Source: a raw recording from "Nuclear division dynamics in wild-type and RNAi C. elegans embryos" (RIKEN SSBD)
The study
A collection of 3D time-lapse recordings of early C. elegans embryos, either wild type (N2) or with one gene silenced by RNAi, made to measure nuclear division dynamics.

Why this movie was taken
It is one recording of many, an embryo after RNAi of mel-28 (C38D4.3); the record also lists a second mel-28 embryo and wild-type embryos filmed the same way. It was not chosen for what it shows and may be uneventful. Imaging is label-free DIC: there is no fluorescent marker, and grey levels show optical relief, not the amount of any molecule. The six panels (three columns, two rows) are six focal planes of the same embryo, 3.5 µm apart, in reading order, so a nucleus can pass from one panel to the next; they are not six embryos. There are 180 frames, 40 s apart, from 0 to 119.3 min; time since fertilisation is not recorded. Scale 0.158 µm per pixel, so a 400-pixel panel is about 63 µm wide. Anterior is not marked. Each frame was shrunk and divided by its median brightness, so overall brightness changes are not meaningful. 19 frames are missing and black; these are gaps in the copy, not events.

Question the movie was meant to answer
When and where do nuclei and cells divide in this embryo, and how do the nuclei look over time, for comparison with wild type?

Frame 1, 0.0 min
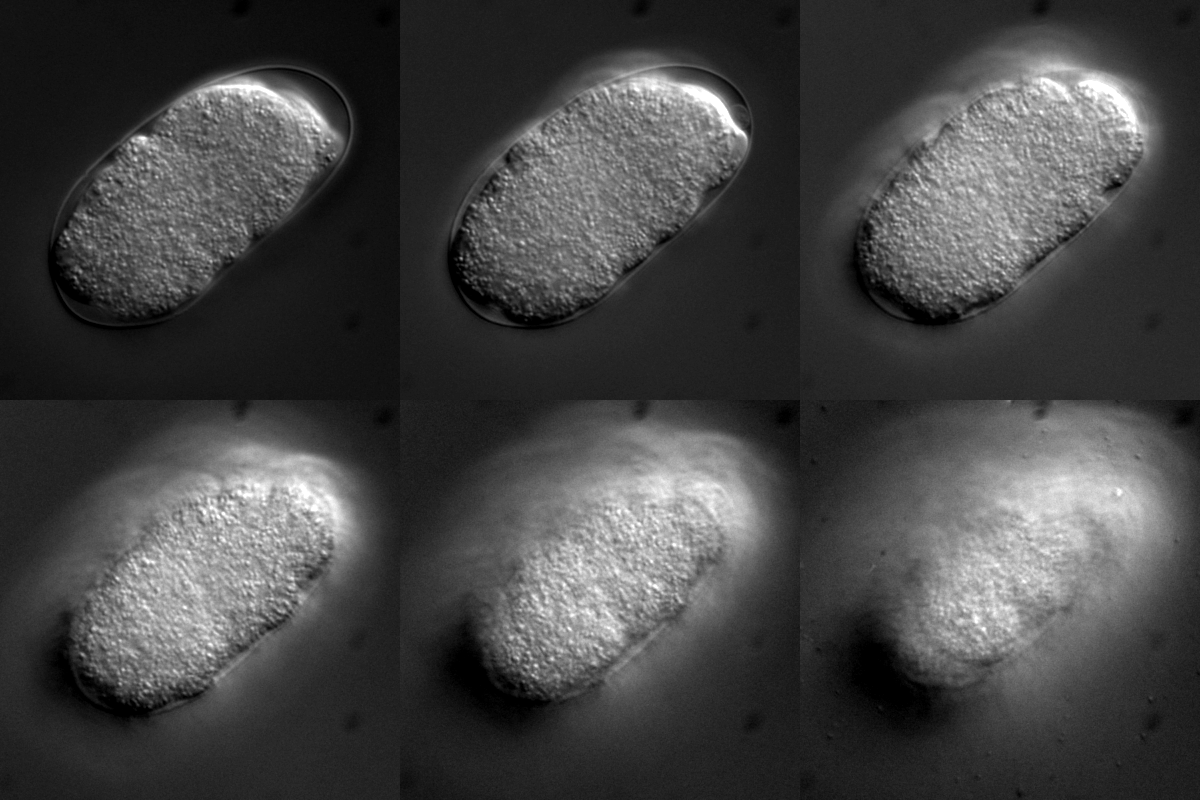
The embryo is a single, undivided *C. elegans* cell inside its eggshell. Yolk granules and other organelles fill the cytoplasm and give the coarse DIC texture; a nucleus normally stands out as a smooth disc because its envelope keeps granules out. In wild type, the sperm centrosome polarises the cortex, the maternal and paternal pronuclei swell and meet, and a posteriorly displaced spindle divides the zygote into a larger AB and a smaller P1, which then divide asynchronously.

The experiment removes MEL-28, the worm ELYS homologue. Other work shows that it binds chromatin and is needed to assemble nuclear pores, so depleted embryos build small, leaky nuclei and segregate chromosomes poorly. The movie will test whether nuclei become visible here, and whether cell division keeps its timing without them.

At present no furrow or membrane crosses the cell and no clear pronucleus interrupts the granules in any plane. The cell surface is uneven, with shallow notches on its flanks, and has drawn away from the shell at one end. This fits the actomyosin ruffling of a zygote soon after fertilisation, probably before pronuclear meeting. Missing pronuclei could reflect this early stage, pronuclei between or outside the planes, or the depletion itself; this frame cannot separate them.

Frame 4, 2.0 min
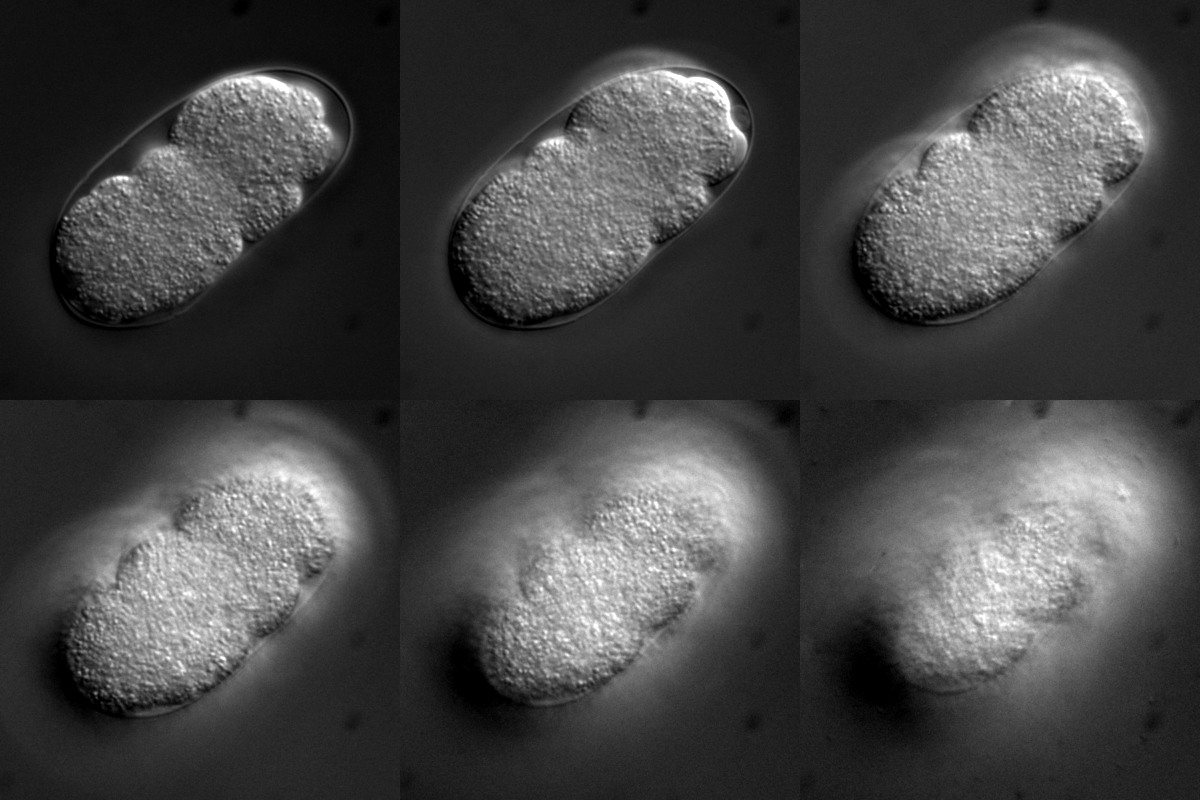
The zygote's actomyosin cortex is contracting strongly, turning the shallow notches into deep, lobed ingressions. They cut in from both flanks around mid-cell and scallop the end facing the gap in the shell, while the opposite end loses its small irregularities and rounds smoothly against the shell. In wild type, the sperm centrosome relaxes the cortex nearest it, and cortical flow confines ruffling to the anterior half. The smooth end is therefore probably posterior and the scalloped end anterior, a first hint that polarity is being established despite MEL-28 depletion.

The deepest constriction is probably an early pseudocleavage furrow rather than cytokinesis: there are several notches rather than one, granular cytoplasm stays continuous through the middle, and no spindle is apparent. A groove across the cell near its surface sharpened by 0.7 to 1.3 min, then softened by 2.0 min, as expected for pulsed contraction.

No pronucleus is yet clear in any plane, so nuclear assembly remains untested.

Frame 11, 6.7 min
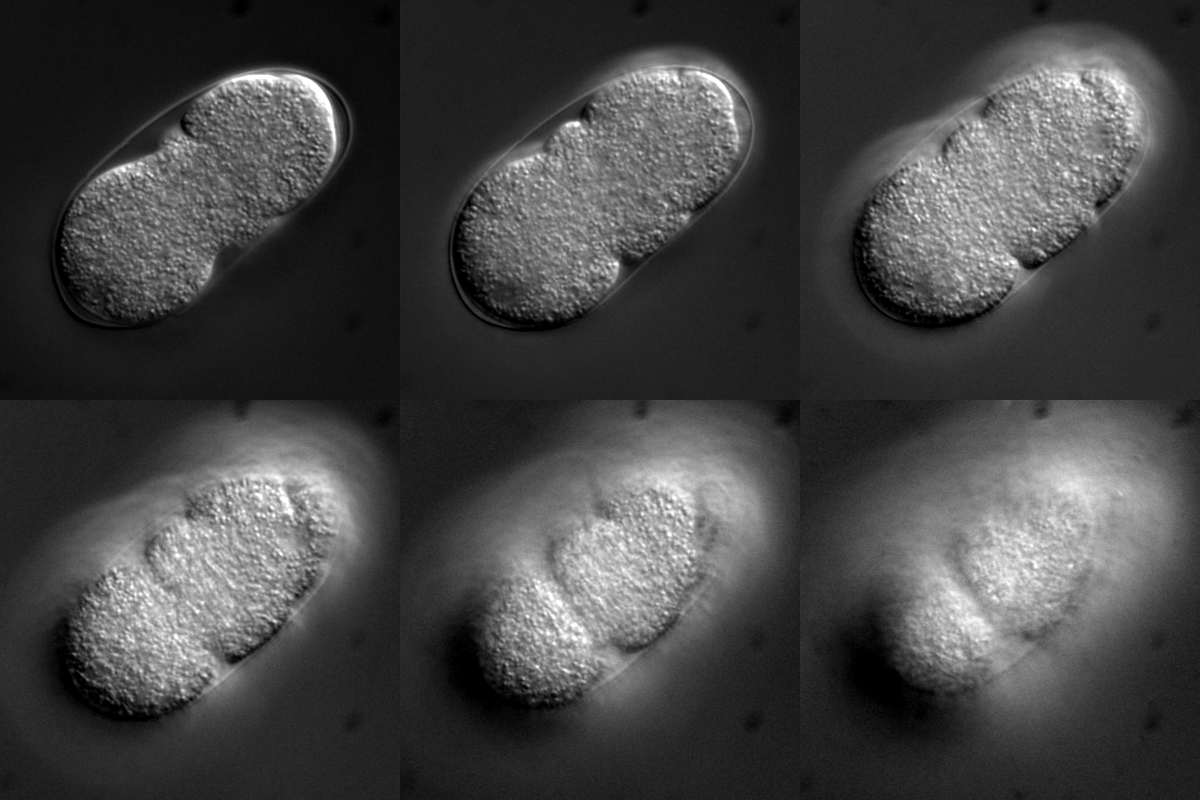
The zygote's cortex is reorganising its contractility, replacing many local ruffles with a broad constriction around the middle. A first constriction was deep in the upper planes by 4.0 min, while a separate groove crossed the deeper cytoplasm nearer the presumed anterior end. The first then relaxed so far on one flank that the flank was nearly straight at 5.3 min. A new ingression formed there by 6.0 to 6.7 min, nearer the presumed posterior end, while the presumed anterior end lost most of its scallops.

The new groove crosses the whole cell in the three planes nearest one surface, but granular cytoplasm still connects the halves in the other planes. It is therefore a partial furrow, not completed division. Pseudocleavage driven by actomyosin remains likeliest: one constriction has already reversed, and no spindle is visible. Because both ends are now fairly smooth, and the furrow re-formed toward the presumed posterior, my axis assignment is less secure.

No plane shows a convincing pronucleus; a slightly smoother patch near the presumed posterior pole is too faint to identify. Small pronuclei expected after MEL-28 loss could be hidden among the granules, so their absence is not established.

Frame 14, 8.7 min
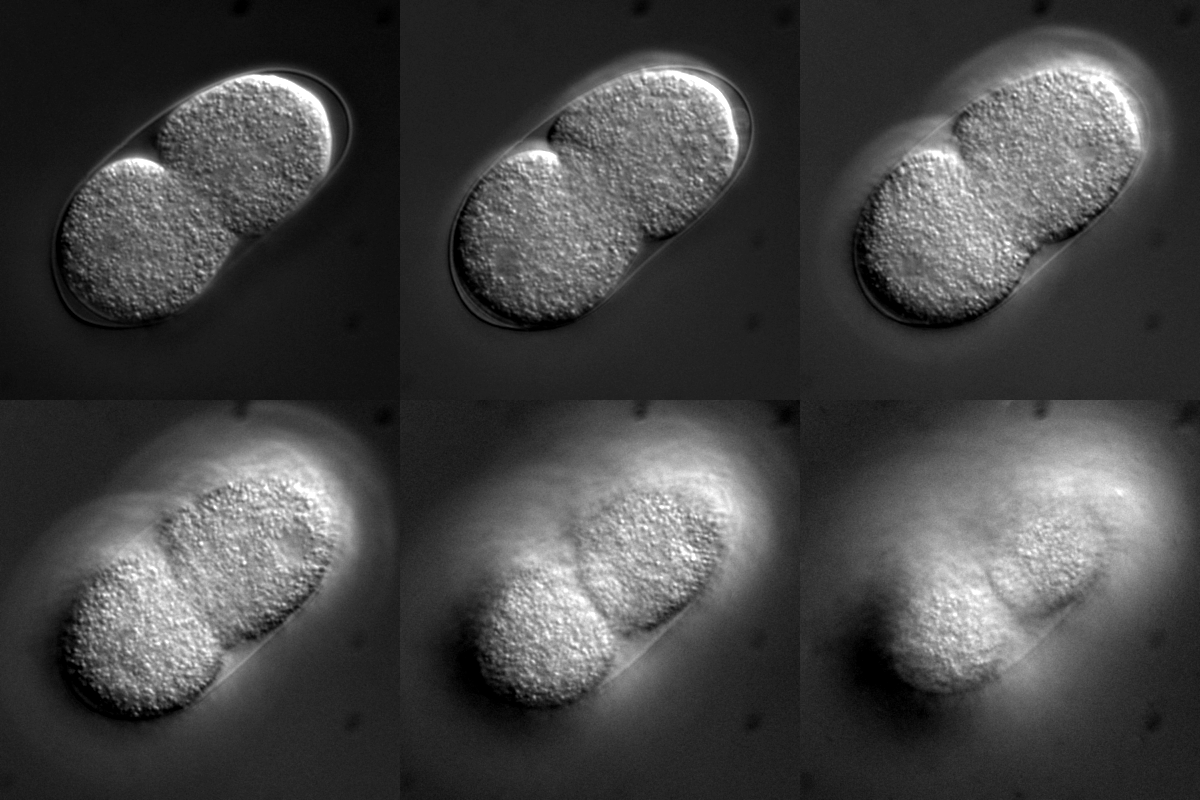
The zygote has gathered its cortical contraction into one mid-cell furrow, typical of peak pseudocleavage. The separate notches on one flank merged by 7.3 to 8.0 min, while the ingression opposite shifted toward the presumed anterior. The flanks now pinch nearly opposite each other, and both halves have rounded up with few ruffles. Granular cytoplasm still joins them in the upper planes and no spindle is apparent, so this is not yet completed cytokinesis.

Granule-poor patches now give the first plausible hint of pronuclei. The faint patch near the presumed posterior pole has persisted and moved roughly 5 µm inward from the cortex since 6.7 min, as a sperm pronucleus pushed and pulled by its centrosomal microtubules might. A second patch is visible near the opposite end from 8.0 min, where a maternal pronucleus would be expected. Both are indistinct, without a crisp boundary, consistent with poor nuclear assembly after MEL-28 loss, but focus or early stage could explain that too. Their arrangement modestly strengthens my original axis assignment.

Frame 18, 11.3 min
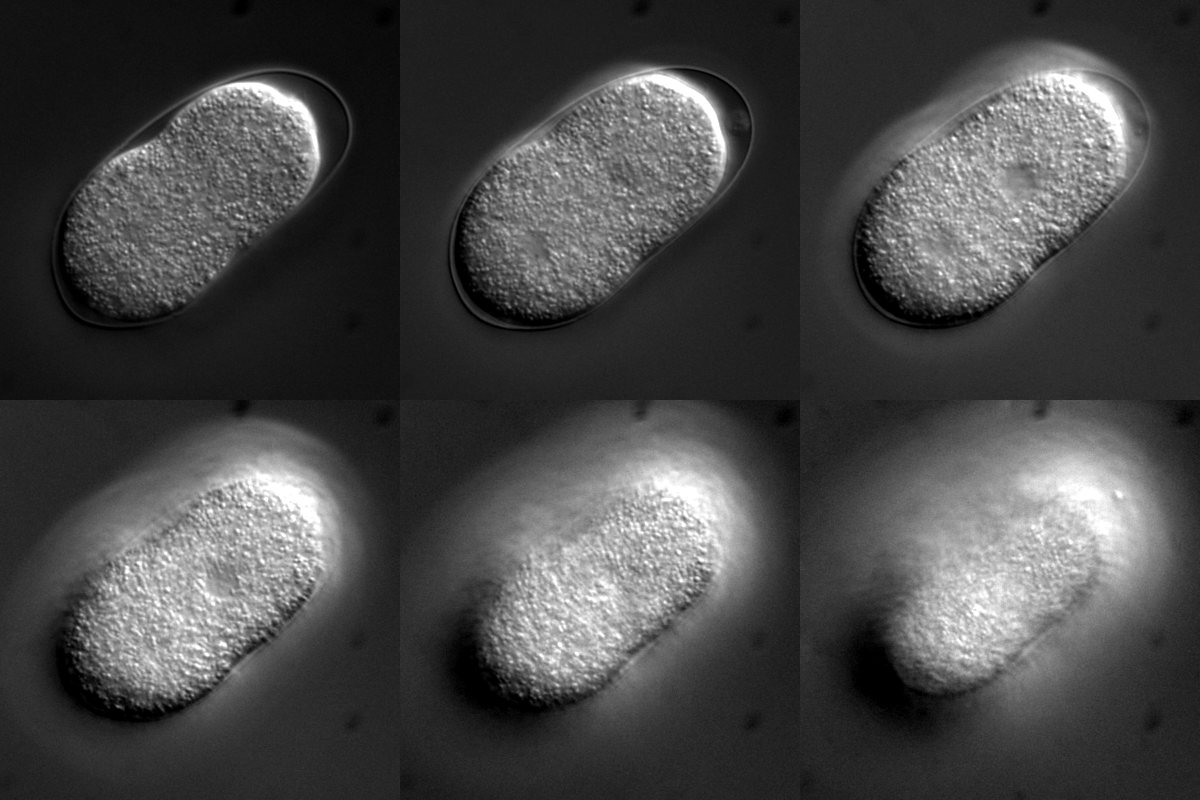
The zygote is relaxing its pseudocleavage furrow while both pronuclei probably travel inward along microtubules. Both flanks still pinched deeply at 9.3 min, then opened steadily to shallow dents, and the groove in the far planes disappeared. Granular cytoplasm now runs uninterrupted between the halves, so this constriction was transient and not cytokinesis.

The patch from the presumed anterior end has moved roughly 12 µm toward the centre, faster after 10.0 min (about 6 µm/min). The opposite patch moved only a few micrometres, leaving them perhaps 17 µm apart. In wild type, dynein pulls the maternal pronucleus along sperm-aster microtubules, often accelerating as it approaches, so this asymmetry strengthens the axis assignment and suggests that aster capture still works after MEL-28 depletion.

The patches are now clearer but small, without the crisp, smooth discs typical of wild-type pronuclei at this stage. That fits defective nuclear assembly, although DIC cannot show the pores or envelope leakiness.

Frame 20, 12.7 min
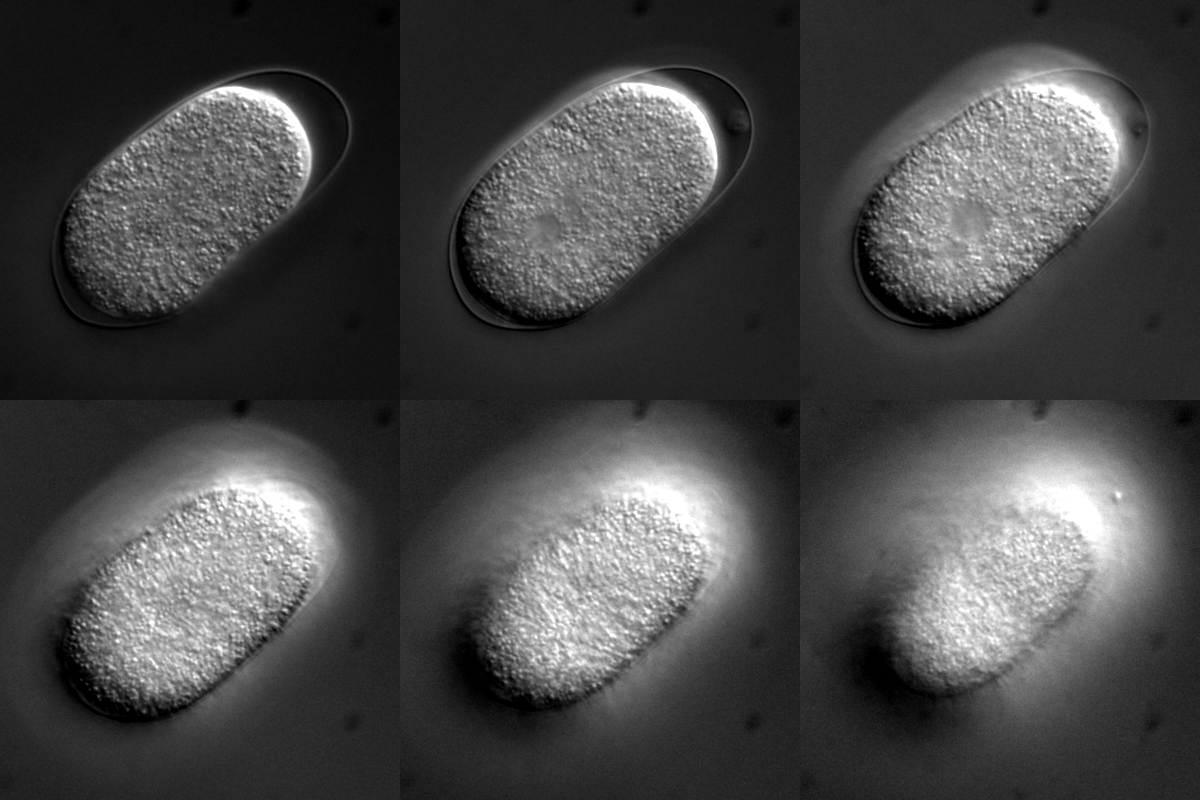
The pronuclei have probably met in the posterior half of the zygote. The maternal one covered about 9 µm between 11.3 and 12.0 min (roughly 14 µm/min), its fastest run so far, then slowed sharply once it reached its partner. In wild type, dynein drives this final rush along sperm-aster microtubules, so its speed here argues that MEL-28 loss leaves the aster and its motors working. By 12.7 min, adjoining planes show clearings only a few micrometres apart, consistent with two touching pronuclei, although their boundary is not resolved.

At 12.0 min the arriving pronucleus briefly looked like a clear disc about 5 µm across, smaller than the usual 8 to 10 µm in wild type. It therefore excludes granules, but probably grew poorly, as expected if nuclear import is weak.

The pseudocleavage furrow has fully relaxed, leaving smooth flanks and one undivided cell. A small body in the gap beyond the opposite end is probably a polar body, which further supports calling that end anterior.

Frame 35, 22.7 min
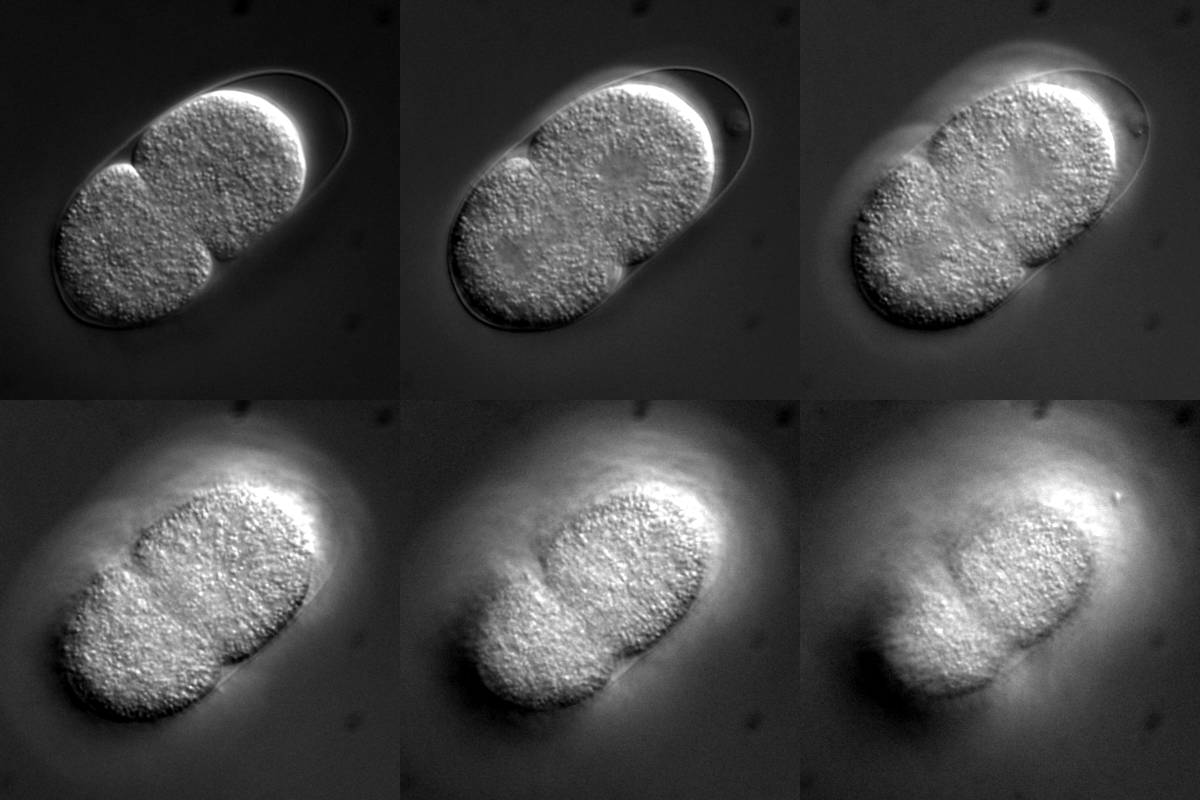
The zygote has gone through its first mitosis and is now in cytokinesis. The paired pronuclei moved several micrometres toward the cell centre, probably with their centrosomes. They were clearest as a small, smooth area up to about 16.0 min and indistinct by 17.3 min, fitting envelope breakdown, though leaky MEL-28-depleted nuclei could fade earlier.

Two poles on the long axis then moved apart. By 21.3 min they were probably about 18 µm apart, and now granule-poor centrosomal areas lie roughly 20 to 22 µm apart, with granules arranged radially around them. Poles therefore still separate despite poor nuclei, consistent with centrosomes and cortical pulling driving the movement. That does not show a normal spindle between them: in other work, embryos lacking mel-28 have severe spindle assembly and chromosome segregation defects (PMC4920428), which would be invisible here.

Unlike pseudocleavage, this furrow forms between two asters. It was barely hinted at 21.3 min and deep by 22.7 min, so the actomyosin ring closes quickly. A smooth midzone still joins the halves in the middle planes. The presumed anterior half (AB) looks slightly larger, supporting preserved polarity.

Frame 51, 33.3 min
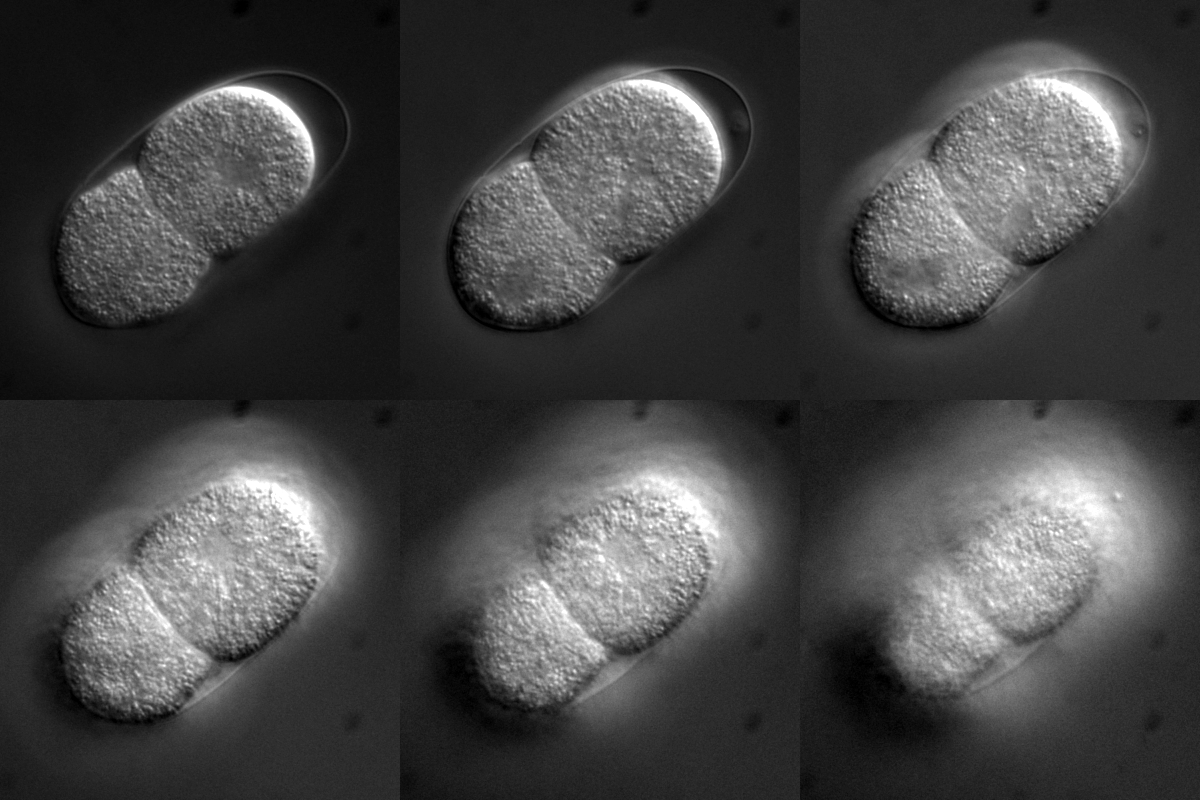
The zygote has completed cytokinesis, and AB and P1 are now probably moving through their first cell cycle. By 24.7 min a boundary crosses the cell in most planes, and it sharpens as the two surfaces press together. AB remains the larger cell, supporting preserved polarity. From about 28 to 30 min it becomes rounder and bulges into P1, perhaps because its cortex is stiffening ahead of mitosis, although cell adhesion could also reshape the contact.

Neither daughter shows the large, crisp nucleus expected in wild type between divisions. P1 gains a diffuse granule-poor area from about 30 min, while AB shows vague clearings at several depths by 33.3 min. In AB these could be centrosomal areas of a transverse spindle tilted through the focal planes, but a poorly formed nucleus remains possible. Persistent lack of clear nuclei now argues more strongly for defective nuclear assembly after MEL-28 depletion. Neither cell has begun to furrow, so their division order is untested.

